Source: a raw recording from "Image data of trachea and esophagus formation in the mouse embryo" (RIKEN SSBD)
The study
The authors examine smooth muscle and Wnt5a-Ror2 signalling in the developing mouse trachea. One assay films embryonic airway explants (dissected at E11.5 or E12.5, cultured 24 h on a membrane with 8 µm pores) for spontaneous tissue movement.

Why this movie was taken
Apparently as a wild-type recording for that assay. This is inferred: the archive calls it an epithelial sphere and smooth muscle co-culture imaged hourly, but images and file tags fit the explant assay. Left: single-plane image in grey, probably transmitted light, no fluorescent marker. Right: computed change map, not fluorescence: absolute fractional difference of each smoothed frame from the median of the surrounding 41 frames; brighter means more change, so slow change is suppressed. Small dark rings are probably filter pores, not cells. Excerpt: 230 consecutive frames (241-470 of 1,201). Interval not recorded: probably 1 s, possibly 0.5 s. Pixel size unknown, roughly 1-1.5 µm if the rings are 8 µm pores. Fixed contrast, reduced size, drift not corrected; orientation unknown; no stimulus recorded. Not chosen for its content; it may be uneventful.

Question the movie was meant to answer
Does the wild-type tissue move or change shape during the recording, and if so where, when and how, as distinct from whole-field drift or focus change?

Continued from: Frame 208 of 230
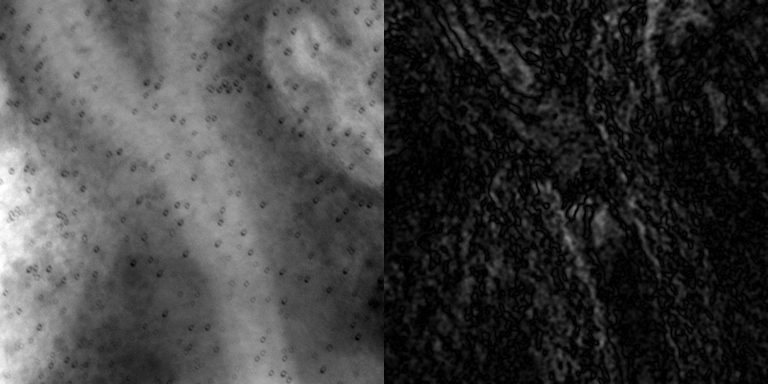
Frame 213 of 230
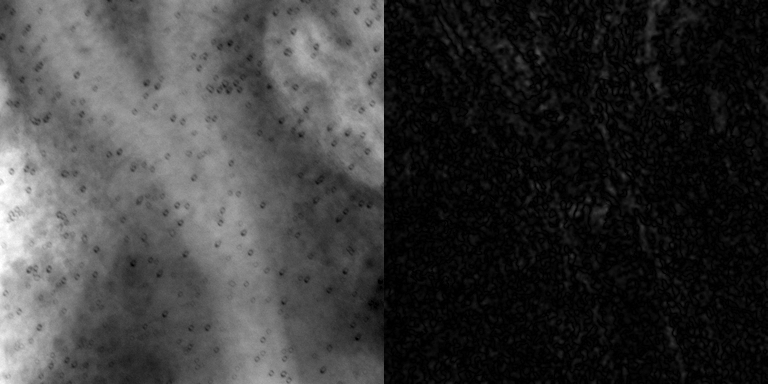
The airway is in the slow tail of its third relaxation, on much the same schedule as the first two. Over frames 208-213, about 2.5-5 s, the upper stem creeps from about two fifths to roughly a quarter of its peak displacement and the arm from a quarter to about a sixth, while the wall signal in the change map sinks close to background without rebounding. Matching stages came near frames 40 and 128, so the slow tail repeats along with the squeeze. Probably most myosin is already off and viscous mesenchyme and luminal fluid are settling.

The texture in the mesenchyme and the arm signal fade first, leaving the stem walls, the short stripes and the patch beside them, as expected with the fork recovering ahead of the stem. The patch shrinks and dims in place with the stripes, so I would now treat it as part of the same late-settling fold or muscle structure rather than a sign of refilling fluid.

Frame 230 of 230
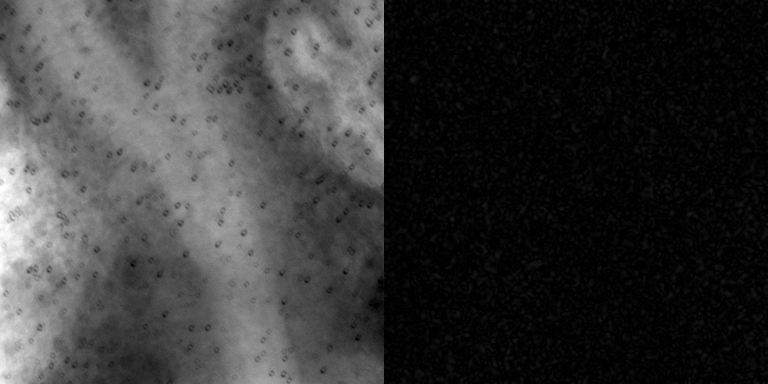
The airway is nearly back at rest, completing its third contraction-relaxation cycle. The stem-wall traces and short stripes are lost from the change map by about frame 219-221, while the grey image shows the walls still easing outward, with roughly a twentieth to a tenth of the peak displacement left by frame 230. The two earlier squeezes had a similar remainder at this stage and lost it later, so this is probably an unfinished tail rather than a lasting narrowing. Tissue recoil and probably fluid pressure restore the lumen after each squeeze.

The wild-type tissue therefore moves locally and repeatedly: closure within about two frames, centred on the fork and upper stem, release that starts at the fork and spreads down the stem, then a slow return and a pause, distinct from the brief field-wide wobbles. Calcium-driven smooth muscle is the likely cause, with recovery between firings setting the interval. However, muscle, calcium and luminal pressure are unmeasured, and a pacemaker outside the field remains possible. Two similar intervals suggest a regular rhythm but cannot establish its stability.

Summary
The explant appears to be a forked embryonic airway, an epithelial tube in mesenchyme, probably squeezed by its own smooth muscle. In other fetal airways a calcium wave in the muscle immediately precedes each contraction, and blocking L-type calcium channels stops it (PMC3840017); elastic tissue and luminal fluid then reopen the tube.

Here the airway squeezed three times. The walls were still until frames 24, 112 and 198, began to move at 25, 113 and 199, and were closed about two frames later (1-2 s). Onsets were 88 and 86 frames apart (roughly 43-88 s). Both sides of the upper stem closed in, narrowing it by about a sixth; the lower stem narrowed much less. The notch wedge broadened and pushed the adjoining arm sideways more than it closed it. Closure spread across the field within about half a frame. Release was slower and staggered: half the displacement was lost at the fork after about 5 frames and in the upper stem 1.5-3.5 frames later, with the lower stem later still. A slow tail (time constant about 12-16 frames) followed and faded 45-55 frames after onset in the first two cycles; the third was still finishing at frame 230. Muscle, calcium and pressure were not measured.

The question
Yes: the tissue moves and changes shape, locally, briefly and repeatedly. The notch wedge broadens, both stem flanks press inward and surrounding tissue is drawn toward the fork (frames 25-29, 113-117, 199-203), then this reverses, fast at first and slowly afterward. During squeezes the pores hold their places while change follows the walls. By contrast, field-wide wobbles at frames 147-149 and 179-181, and weaker ones elsewhere, mark the pores themselves, without narrowing. Pores and tissue also creep slightly together over the excerpt, a slow drift the map suppresses. The map also hides most of each slow reopening and adds faint wall signal just before each squeeze, when the grey image shows none.

The movie answers clearly where and when fast movement occurs and how the wall deforms; the driver, true size in micrometres and behaviour outside the focal plane remain unresolved.

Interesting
1. Squeezes recur at similar intervals, and the third came on schedule despite two wobbles. This could reflect a pacemaker with calcium refilling; other fetal lungs have pacemaker regions in the proximal airway (PMC3840017). Recurrence is well supported, regularity only moderately, with two intervals. Test: longer recordings with calcium imaging, blocking L-type channels or store release, and cutting the explant to isolate the fork.

2. Closure is almost simultaneous, but release runs from the fork to the stem over a few frames, in all three cycles. Fork muscle could be active for a shorter time, its wall could recoil more stiffly, or fluid moving from fork to stem could delay the stem. The order is well supported, the cause is open. Test: faster calcium imaging with displacement tracking, opening the tube to release pressure, then staining the same explant for smooth muscle actin.

3. Short stripes across the upper stem settle a little after the flank beside them in the second and third squeezes, but hardly in the first, fading in place (frames 124-131 and 208-216). They could be epithelial folds smoothing out or muscle bundles relaxing late. Late fading is fairly certain; identity is a guess. Test: membrane and muscle reporters in live confocal stacks, with myosin inhibition.

